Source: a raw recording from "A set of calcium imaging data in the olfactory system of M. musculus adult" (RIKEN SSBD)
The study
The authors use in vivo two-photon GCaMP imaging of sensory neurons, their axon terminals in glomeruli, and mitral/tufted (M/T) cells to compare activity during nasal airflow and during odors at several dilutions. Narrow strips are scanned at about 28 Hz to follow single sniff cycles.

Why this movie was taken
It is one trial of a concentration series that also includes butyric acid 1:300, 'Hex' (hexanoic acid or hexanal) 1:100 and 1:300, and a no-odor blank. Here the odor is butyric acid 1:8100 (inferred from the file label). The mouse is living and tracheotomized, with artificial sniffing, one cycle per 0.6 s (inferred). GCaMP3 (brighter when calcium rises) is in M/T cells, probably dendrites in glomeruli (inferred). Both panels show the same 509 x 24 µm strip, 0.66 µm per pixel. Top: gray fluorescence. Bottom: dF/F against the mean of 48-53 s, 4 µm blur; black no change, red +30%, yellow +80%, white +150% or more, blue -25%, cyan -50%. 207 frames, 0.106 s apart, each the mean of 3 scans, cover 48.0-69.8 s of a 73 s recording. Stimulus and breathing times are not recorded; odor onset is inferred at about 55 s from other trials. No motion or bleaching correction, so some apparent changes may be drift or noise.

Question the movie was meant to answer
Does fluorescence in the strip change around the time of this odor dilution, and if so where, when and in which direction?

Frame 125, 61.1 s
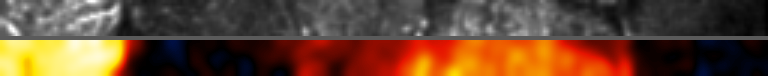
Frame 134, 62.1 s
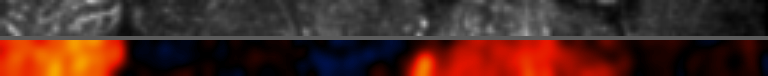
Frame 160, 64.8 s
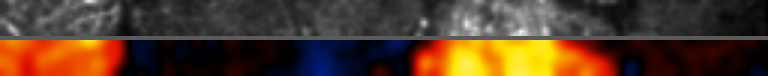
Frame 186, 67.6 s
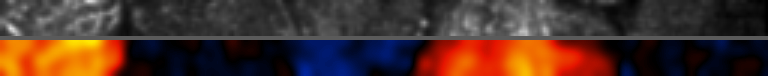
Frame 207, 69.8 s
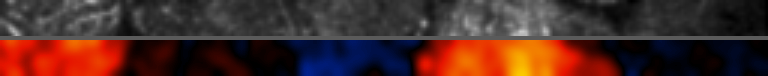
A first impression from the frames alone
Activity regrows after the odor's likely end and then persists. Seen: after falling to about +26-30% at 62.1 s, the patch climbs over several sniffs, in both troughs and peaks, to about +75% by 64.8 s, and is still near +42-75% at 69.8 s. Odor removal plus GCaMP3 decay predicts a monotonic fall. The regrown level exceeds that late in the odor. Inference: release from terminal inhibition, recovery of adapted receptors to lingering dilute odor, or a true off-response. Recovery of adapted receptors would fit a patch that also responds more weakly to the stronger odor.

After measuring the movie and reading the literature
Butyric acid response regrows after the odor ends
In one trial in one mouse, one patch of the olfactory bulb dimmed when a weak butyric acid odor apparently stopped, then brightened again over about three seconds in a strong sniff-by-sniff rhythm, for a cause that this recording cannot settle.

The cause of this event is not established: there is no odor sensor, no repeat of the trial and no recording of receptor terminals. The event itself is real. In 1 of 4 odor trials, one patch of presumed mitral/tufted dendrites brightens again after the odor's inferred end.

The patch responds first to butyric acid 1:8100, fades from a sniff-mean dF/F of 1.32 to 0.54 late in the odor, dips to 0.42, regrows to 0.59 and is at 0.54 when the movie ends. All 27 blocks of the patch exceed their dip, and 21 of 27 exceed their late-odor level. The excess over late odor is only 0.06, within the blank's slow drift, so the firm claim is the regrowth after the dip. The deepest quoted value, 26-30%, is a sniff trough. The result survives fitting out the sniff rhythm, appears in both panels, and is not motion.

The rhythm changes too. Sniff-locked amplitude rises from 0.03 before and 0.05 during odor to 0.15 after, and its phase moves from 226 to 348-17 degrees. Sniff-locked drive continues after the inferred offset; whether it is odor or airflow is untested.

It does not recur in this patch after butyric acid 1:300 (0.14 to 0.06), Hex 1:100 (0.20 to 0.08), Hex 1:300 (0.11 to -0.11) or the blank. A left patch shows a smaller recovery in 2 of 2 butyric trials, weak in this one, and in no Hex trial. That suggests, from few trials, a link with butyric acid.

Residual dilute acid acting on a recovering patch is my first inference (about 40%). The patch prefers the weaker odor, and before the 1:300 odor its rhythm is already large and shifted, unlike the other 4 baselines, as carry-over would give if file order is trial order. Several measurements disagree: the patch does not regrow after 1:300, the left patch's post-odor rhythm is nearly opposite its odor rhythm, the left patch is not brighter before 1:300, and the baseline before the next file is ordinary. A circuit off-response (about 35%) is nearly as likely, but Hex drives the patch strongly without such a response, and the far-right region's late rise also occurs in the blank. That blank change keeps an airflow, valve or state change open (about 17%).

Nearest opened paper: PMC13066794 reports post-odor responses lasting seconds in mouse M/T glomeruli. Non-monotonic concentration responses are also known (PMC11908152). What is left is one instance of fading, dipping and regrowing in the same patch after a weak odor. The presumed source paper could not be read.

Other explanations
1. Circuit off-response or release from inhibition, no residual odor, about 35%. For: B's post-odor phase (348-17) is near region D's (334-2); A's rhythm inverts. Region D (far right) is flattened in 4 of 4 odor trials (sniff amplitude about 0.001) and rises after offset in 4 of 4. Against: D also sinks and rises later in the blank (-0.04 to +0.02), so D's rise is not purely odor-driven; B does not regrow after Hex in 2 of 2 trials though Hex drives B strongly; B differs from its own baseline rhythm.
2. Second odor wave, valve or flow change, about 17%. For: no odor or airflow trace; the blank also changes around 56-66 s in several regions, so the flow, valve or brain state may vary. Against: A peaks at 63.6 s and declines, B at 65.7 s and persists; q2 and the neighbouring spot do not rise; B in the Hex trials and blank shows no regrowth.
3. Intrinsic persistent M/T discharge, about 5%. For: lasts at least 7 s. Against: strongly sniff-locked.
4. Motion, focus, display, bleaching or indicator artefact, about 3%. Against: sub-pixel shifts, local, both panels, 27 of 27 blocks rise.

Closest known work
Nearest opened: PMC13066794 (passages). Mouse M/T glomerular dendrites and locust neurons have OFF responses lasting seconds after odor, in ensembles nearly exclusive of and anticorrelated with ON responses; PID-checked 5 s odors at fixed concentrations; concentration dependence left untested. Same: long post-odor activity in M/T glomeruli. Left as new: one patch that is ON, fades and re-excites, after one dilution in one trial, resolved by sniff.
PMC11908152 (opened, passages): nearly half of M/T glomeruli respond non-monotonically to concentration, modelled with interglomerular inhibition. Same: weaker to stronger odor. Differs: no post-odor regrowth in the passages.
PMC8059884 (opened, passages): glutamate input to M/T dendrites can return slowly after odor; adapting, facilitating and biphasic input. Differs: no dip and regrowth in the passages.
Patterson et al. 2013, PMC3761593 (not readable; title only): odor afterimage. Matsumoto et al. 2009 (not opened; cited): odor-induced persistent mitral discharge. PMC3578271 (not opened; abstract): juxtaglomerular neurons code odor offset.

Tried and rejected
Cannot be run: odor sensor, sniff trace, repeats, receptor terminals, drugs.
Raw-data handling: each frame averages 3 scans and sniffs span about 5.7 frames, so sampling could bias single-frame values and 0.6 s means; a fit with sniff harmonics removed gives the same result in both panels. The 4 um blur could mix neighbours, but B's neighbour falls while 27 of 27 B blocks rise; the gray panel is separate from the dF/F blur and baseline, though lightly smoothed. The excerpt ends at 69.8 s, so how long the state lasts is unknown, and 'persists' means to the end of the movie.
Motion: shifts at most 0.15 enlarged px in this movie. Simple indicator decay: B decays after both Hex odors by the same measure.
Against my reading: B after 1:300 falls (z -14); A's recovery in this trial is weak (z 2.4); D also rises in the blank, so my earlier use of D as a clean offset marker is weakened. The sharp odor end rests on A's fall at 61.2-61.8 s in both butyric trials and B's fall in both Hex trials.
Carry-over: B/q2 1.15 before 1:300 vs 0.87-0.92 elsewhere, but B/D is not distinctive and A/q1 is low. Phases were aligned by q1, q2 and D baseline rhythms (agreement within about 26 degrees).

